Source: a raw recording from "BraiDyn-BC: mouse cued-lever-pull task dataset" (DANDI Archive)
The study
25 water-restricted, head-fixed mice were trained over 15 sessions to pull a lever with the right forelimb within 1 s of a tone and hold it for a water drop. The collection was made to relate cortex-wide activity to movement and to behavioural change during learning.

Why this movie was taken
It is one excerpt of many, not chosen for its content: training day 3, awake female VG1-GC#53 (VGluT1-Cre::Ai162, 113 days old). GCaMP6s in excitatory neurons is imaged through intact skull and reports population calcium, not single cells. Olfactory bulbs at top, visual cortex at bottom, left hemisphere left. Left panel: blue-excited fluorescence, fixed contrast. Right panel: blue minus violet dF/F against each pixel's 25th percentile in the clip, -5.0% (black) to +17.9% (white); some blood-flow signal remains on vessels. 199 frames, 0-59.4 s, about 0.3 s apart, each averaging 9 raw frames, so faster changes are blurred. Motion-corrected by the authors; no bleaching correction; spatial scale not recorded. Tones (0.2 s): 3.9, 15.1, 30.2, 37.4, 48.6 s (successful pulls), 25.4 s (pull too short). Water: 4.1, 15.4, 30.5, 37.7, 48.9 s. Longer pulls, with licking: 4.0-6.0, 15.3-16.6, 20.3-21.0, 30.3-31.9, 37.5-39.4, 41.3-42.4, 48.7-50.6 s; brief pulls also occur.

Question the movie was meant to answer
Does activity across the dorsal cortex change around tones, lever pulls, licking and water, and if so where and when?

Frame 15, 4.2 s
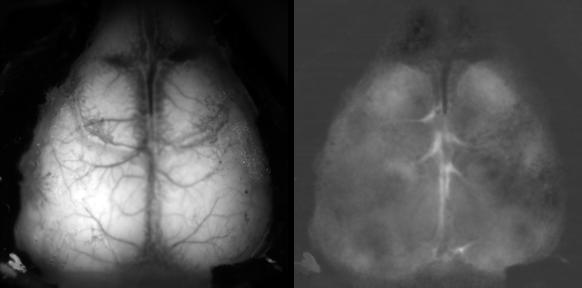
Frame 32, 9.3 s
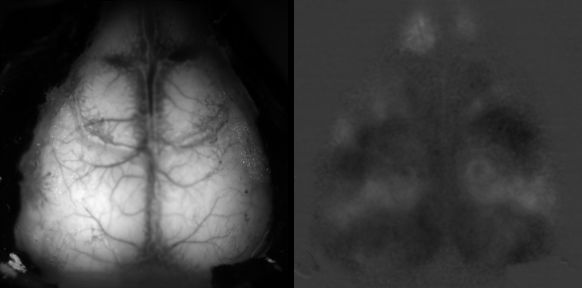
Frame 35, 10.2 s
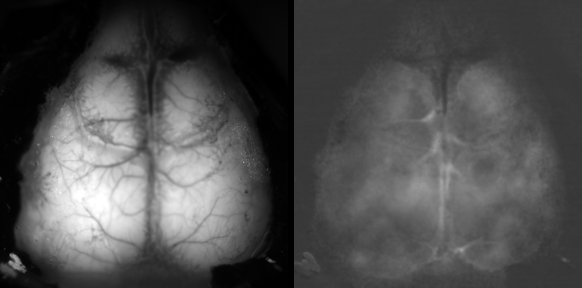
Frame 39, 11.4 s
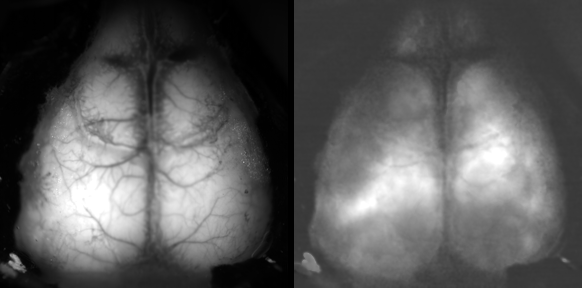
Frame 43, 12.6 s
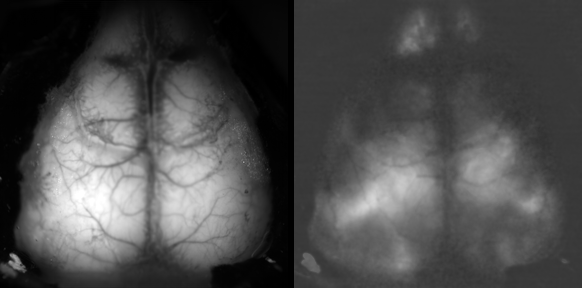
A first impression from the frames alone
The single failed tone arrived in the opposite cortical state from the five rewarded tones. Frames: the rewarded tones at 3.9, 15.1, 30.2, 37.4 and 48.6 s were preceded by raised frontal cortex, bulbs not raised or below baseline, and parietal cortex low on both sides or, at 15.0 s, only on the right (3.3, 15.0, 30.3, 37.2, 48.3 s). The unsuccessful tone at 25.4 s came with parietal foci and bulbs bright and frontal discs low (25.2 s). Background: that pull was too short. Inference: the frontal-high, parietal-low pattern may mark readiness to pull and hold, and a moving or re-posturing animal may be unready when cued. This goes beyond saying the cue does not start frontal activity. With one failure it is only a hypothesis, and body movement before the tone may explain both the map and the failure.

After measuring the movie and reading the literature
This clip's failed tone came during body movement
In this one-minute clip the single tone followed by a failed lever pull came while the mouse was moving and its body-related cortex was active, which probably explains the different brain map, and in two other mice only two of three failed or rewarded-looking comparisons could be judged from very few trials, so no readiness signal is established.

The decisive test, predicting outcome from the pre-tone map over all 223 trials with full-rate movement and video, could not be run. What follows rests on 6 tones in this clip and 13 in three other mice.

A mouse's cortex looks different when it moves and when it is still, and a tone can arrive in either state. Five tones here led to rewarded pulls and one, at 25.4 s, to a pull released too early. The first reader saw the failed tone arrive with bright medial parietal cortex and bulbs and dull frontal cortex.

The contrast is in the pixels. Frontal minus parietal signal was -7.6% before the failed tone and +11.9, -0.6, +14.5, +6.9 and +4.5% before the rewarded ones, for all windows tried. It is less tidy than described: frontal cortex was clearly high before 2 of 5 rewarded tones, and the failed tone's map is an ordinary one for this clip (27th percentile). One failure being lowest of six has a chance of 1/6.

Movement probably accounts for the map. The parietal signal follows the load sensor in 4 of 4 task movies (rho 0.70 to 0.90), though weakly at rest (0.38). Load was about twice the session average from 20 s through the failed tone and 0.1-0.5 in the bin before each rewarded tone. The failed-tone bin lies on the load-predicted line (leave-one-out residual -0.8%), although the bin before lies 2.9% below it. The task delays tones after lever pulls but does not require a still body.

Readiness is not established. Of 4 failed tones in three mice, 2 came in the supposed ready state (95th and 97th percentile), and one rewarded tone came with frontal cortex low and bulbs bright. In the two other movies with failures, rewarded exceeded failed in 3 of 6 pairs. In 8 uncued pulls the signal did not predict hold (rho 0.0).

Some measurements lean the other way. The signal was positive before 9 of 12 rewarded and 3 of 7 unrewarded tones (p 0.14), and adjusted for load it still leaned that way in the bin before the tone (AUC 0.82, p 0.06). One failed tone followed low load yet had a low signal. With so few tones, readiness is neither shown nor refuted.

The source paper, as far as read, shows no pre-tone map by outcome. The movement contrast is known, and a preprint abstract reports that cortex-wide state at the cue predicts lever pulling.

Seen: the contrast and its link to load. Inferred: that movement made the map. Untested: why this pull was short.

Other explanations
1. Readiness state (first reader): frontal-high/parietal-low marks readiness to pull and hold.
AGAINST: 2 of 4 failed tones in 3 mice came in the supposed ready state (95th, 97th percentile), and 1 rewarded tone (33.6 s, rec_16131106) came with frontal low and bulbs bright. In 8 uncued pulls D does not predict hold (rho 0.0): the 1.1 s pull at 41.3 s began with frontal at its 1st-4th percentile.
FOR, all non-significant: D was positive before 9 of 12 rewarded and 3 of 7 unrewarded tones; AUC 0.71 in dF/F, p 0.14, 0.66 in percentiles, p 0.27, and 0.58, p 0.67 without this movie. Load-adjusted D in the bin before the tone leans the same way (AUC 0.82, p 0.06, 10 against 5 tones); in the bin holding the tone 0.68, p 0.23; failed only 0.52, p 0.95. Hold over all 14 pulls correlates with D (rho 0.71, p 0.004), plausibly because rewarded holds are prolonged by drinking (inference). So not shown and not refuted; about 10% as a predictor beyond movement of holding too briefly.
2. Movement before the cue lowers the chance of reward. Pre-tone load, rewarded against unrewarded: AUC 0.32, p 0.20; failed only 0.42, p 0.67. Not shown; about 25%.
3. Anticipation: rewarded pulls begin 0.1-0.2 s after the tone, the failed one 0.3 s after (metadata), so some frontal rise may belong to pulls already prepared. About 25%; not testable at 0.3 s.
4. Blood flow, image motion or display scaling: under 5%.
Rivals 2 and 3 can hold together with the best explanation.

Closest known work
Nearest for the movement account: PMC10592480 (opened, passages): hindpaw cortex is strongly active in locomotion, while anterior lateral frontal cortex fluctuates strongly at rest and less in movement. Same: the parietal/frontal contrast of moving and still mice. Different: wheel locomotion, no task.
Nearest for the readiness idea: PMC13738511 (opened, abstract only; arXiv copy PMC13746218 likewise): the phase of a spontaneous cortex-wide mode when a cue arrives predicts whether a mouse pulls the lever. Same: ongoing state at the cue and lever response. Different: pulling or not, rather than holding too briefly; its dataset is not named there.
PMC9671502 (opened, passages): body movement falls and cortex changes seconds before self-initiated lever pulls. Different: no cue, no failed cued hold.
PMC7758730 (opened, passages): global pre-stimulus low-frequency power is higher before misses, in an enforced quiet period. Different: visual choice, power rather than regional level.
Left as new: only whether regional level at the tone predicts too short a hold beyond movement, which this material does not establish.

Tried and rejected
- Pre-tone windows of 1 to 7 frames: the failed tone stays lowest.
- Frontal, parietal, bulb percentiles over 19 tones: AUC 0.53, 0.29, 0.24; lowest p 0.08 (bulbs), 0.32 without this movie.
- Load-adjusted D and load alone against outcome: lowest p 0.06 of ten tests, uncorrected, tones pooled across mice as if independent.
- Hold against pre-pull D: rho 0.71 in 14 pulls, 0.0 in the 8 uncued.
- Motion, drift, saturation, duplicates: none sufficient.
- ROIs placed by eye, not by atlas. Area names are probable only.
- Correction to my first report: load in the bin before rewarded tones is 0.1-0.5, not 0.1-0.8.

